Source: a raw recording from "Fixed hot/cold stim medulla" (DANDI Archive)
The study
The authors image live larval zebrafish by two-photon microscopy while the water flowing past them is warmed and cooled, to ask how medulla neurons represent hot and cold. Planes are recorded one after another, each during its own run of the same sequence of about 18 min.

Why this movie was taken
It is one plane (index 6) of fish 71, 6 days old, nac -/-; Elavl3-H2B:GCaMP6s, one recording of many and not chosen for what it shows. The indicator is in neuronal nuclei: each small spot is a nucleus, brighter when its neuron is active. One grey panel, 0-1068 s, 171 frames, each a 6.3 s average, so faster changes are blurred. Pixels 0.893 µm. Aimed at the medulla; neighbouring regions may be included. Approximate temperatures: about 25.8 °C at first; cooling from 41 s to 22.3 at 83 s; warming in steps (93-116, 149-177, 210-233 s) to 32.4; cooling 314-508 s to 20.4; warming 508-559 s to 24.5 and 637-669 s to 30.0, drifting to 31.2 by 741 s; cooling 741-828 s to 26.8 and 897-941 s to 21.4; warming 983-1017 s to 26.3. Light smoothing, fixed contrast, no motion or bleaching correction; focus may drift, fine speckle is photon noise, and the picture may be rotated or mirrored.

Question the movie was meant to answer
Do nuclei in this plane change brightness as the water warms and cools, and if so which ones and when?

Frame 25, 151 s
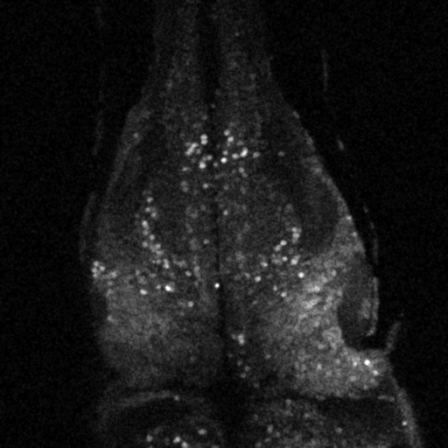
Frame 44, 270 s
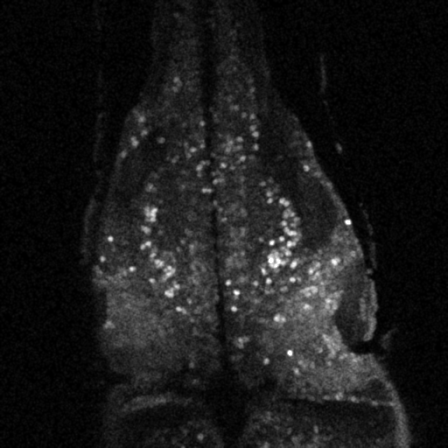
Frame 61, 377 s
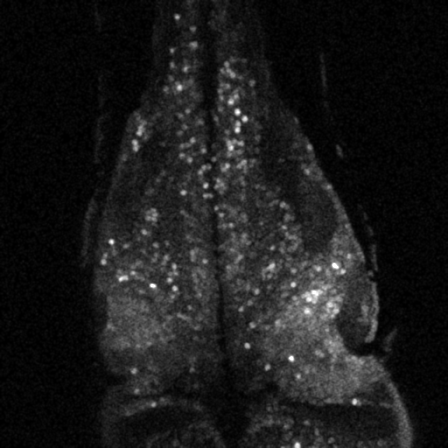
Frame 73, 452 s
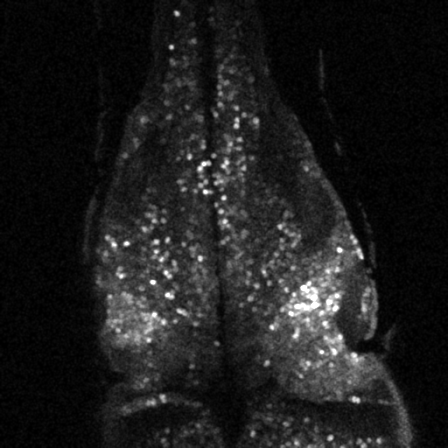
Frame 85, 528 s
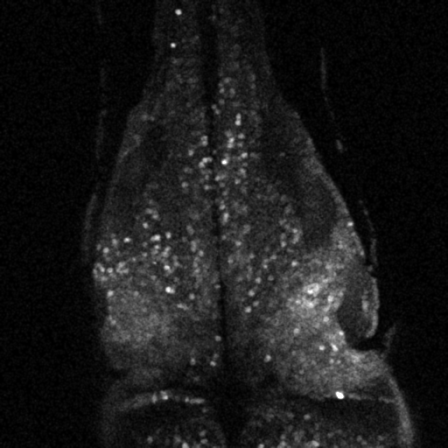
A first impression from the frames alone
Curved rows switch on near the same modest warmth in three different warmings and hold their activity. Frames and earlier matching show rises at about 163, 647 and 1024 s, all near 26-27 °C although start temperature, step size and history differ. The rows are weak at 572-578 and 609-635 s near 25 °C and stay bright through 729 s. They are also bright in the other focal view at 270-333 and 760 s, then weaken as water cools. Inference: a warmth signal above a set point rather than a rate signal. The third rise comes after heating ended, so lag, integration or rebound from cold remain open.

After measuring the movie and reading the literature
Warm water keeps hindbrain neuron rows active
In one recording of a larval zebrafish, two mirror-image rows of hindbrain neurons became active in all three warmings at about 26-27 °C and stayed active while it was warm, but the same rows also lit once at a steady 25 °C and the temperature of onset was not fixed in five other recordings, so a temperature set point is not shown.

Two tests this claim needs could not be run: tail recording, and plateaus in random order. What drives the rows is therefore untested.

What is seen: in this one plane of one fish, two mirror-image rows of medullary nuclei beside the lateral neuropil brighten in 3 of 3 warmings, at about 157-163, 641-647 and 1024 s. The population crosses half its warm level at 26.5, 26.6 and 26.3 °C. Of 32 nuclei picked on the first warming, 94% and 91% rise in the next two. They never drop below 0.80 of the plateau level in 22 plateau frames. At 26.5 °C at the end they stand at 0.86 of the plateau, against 0.43 at 25.7 °C.

Focus flips between two states during the run, but all three rises lie within one. Averaging to 6.3 s could merge bursts into apparent persistence; it cannot make the rises.

Level predicts the rows better than rate: rate is the worst temperature model in 4 of 4 movies fitted. Warmth relative to a slow mean fits as well as linear level, so adaptation is open.

A set point is not established. At 591 s, with water at a steady 25.0 °C, the rows lit almost fully and faded in about 20 s, with 75% of the warm nuclei. Abrupt rises at steady water below 26 °C number 6, in 4 of 6 movies, none in fish 95 or plane 3. Onset temperatures of single nuclei are spread and not clearly conserved. Warm rows are clear in 3 of 5 other movies and weaker in 2, but none cleanly repeats an onset near 26-27 °C; half-maxima run from 24.7 to 31.1 °C. Linear level slightly beats a threshold in 3 of 4 fits. Planes 2 and 3 reach about half level early in the third warming, at 21-24 °C, partly at a focal flip.

My best guess, about 40%, is a premotor or mixed population more active when warm. Left and right fluctuate together in 6 of 6 movies. Against it, the main movie shows no separate episodes on the plateau (0 in 27 steady warm frames), jitter is a poor proxy, and free-swimming bout rate is essentially unchanged above 26 °C (PMC8456632). A graded sensory signal remains a serious rival.

Nearest opened paper, PMC10310322, already reports temperature, behaviour and mixed encoding in heated larvae, with behaviour-driven cells enriched in hindbrain. Only the row arrangement may be new. Decisive test: random plateaus from 24 to 30 °C with tail recording, asking whether rows stay bright between bouts.

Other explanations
1. Graded warmth-level sensory signal without a threshold, with unrelated events. For: linear level does slightly better than a sigmoid in 3 of 4 fitted movies (0.70 v 0.60, 0.52 v 0.50, 0.60 v 0.56); fish 95 rows 0.079 near 27 °C against 0.230 near 31.7 °C. Against: sigmoid better in the main movie (0.70 v 0.52), abrupt rise and saturation there. About 27%.

2. Sensory warmth signal with a set point near 26-27 °C, independent of movement. For: three half-maxima within 0.3 °C and no dips on the main plateau. Against: 591 s event, spread between nuclei, 0 of 5 other movies cleanly agree. About 18%.

3. Warmth relative to a slow running mean (adaptation). For: held-out fits equal linear level in all four movies (0.52, 0.70, 0.53, 0.61). It is not excluded. Against: worse than the sigmoid in the main movie. About 8%.

4. Rate of warming or rebound from cold. For: planes 1 to 3 do rise early in some warmings: plane 2 at 113 s and 24.2 °C, and at 999 s and 22.6 °C; plane 3 reaches 0.51 of plateau at 993 s and 22.6 °C. Against: several of these coincide with the focal flip, rate fits fail and plateaus hold. About 4%.

5. Focus or motion artefact. Against: rises within one focal state, background-subtracted, bilateral, several planes. About 3%.

Direction dependence: other nuclei, chosen as bright on the hot plateau in the other focal state, fell through half at 29.3 and 28.6 °C on cooling in the main movie, 27.4-30.8 °C over six movies, above the 26.5 °C onset. This goes against a simple fixed set point, but cells and focus differ.

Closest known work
Nearest opened: PMC10310322 (passages). Same: heated larval zebrafish, single neurons encoding temperature, behaviour or both, behaviour-driven neurons enriched in hindbrain, several temperature receptive fields. Differs: the passages read do not describe medullary rows, a common activation temperature or steady-temperature events in the same cells. Left as possibly new: these bilateral rows and their level-like response; no principle is new.

PMC12151342 (passages): mixed-selectivity thermosensory and motor neurons modelled from those data; no new imaging.

PMC8456632 (passages): swimming at 18-33 °C; mean interval between bouts falls from 1.4 to 1 s between 18 and 26 °C and is then essentially unchanged, which does not predict a switch on above 26 °C and so counts mildly against a bout-rate account. Behaviour only.

PMC10545542 (passages): medullary V2a neurons active in swims and struggles; at 20 °C, no thermal stimulus, other label.

PMC5985529 and PMC10849091: tried, not in the open collection; leads only.

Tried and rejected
Focus flip as cause of the main rises: rejected. Pure rate code: rejected in 4 of 4 fits. Jitter and edge sharpness as swim proxies: too weak. Hysteresis: not testable, nuclei and focus differ. Looking for separate episodes on warm plateaus: not found in the main movie (0 in 27 steady warm frames), while steady-warm rises exist elsewhere (plane 3 4, plane 2 4, plane 1 0, fish 95 1, fish 62 5; 14 in 184 frames against 6 in 273 cool). A check failed on a library argument and was rerun as a check. Caveats: temperatures are interpolated from the caption; warming rates of the first two rises are alike; at most 0.4% of main-movie pixels saturate.

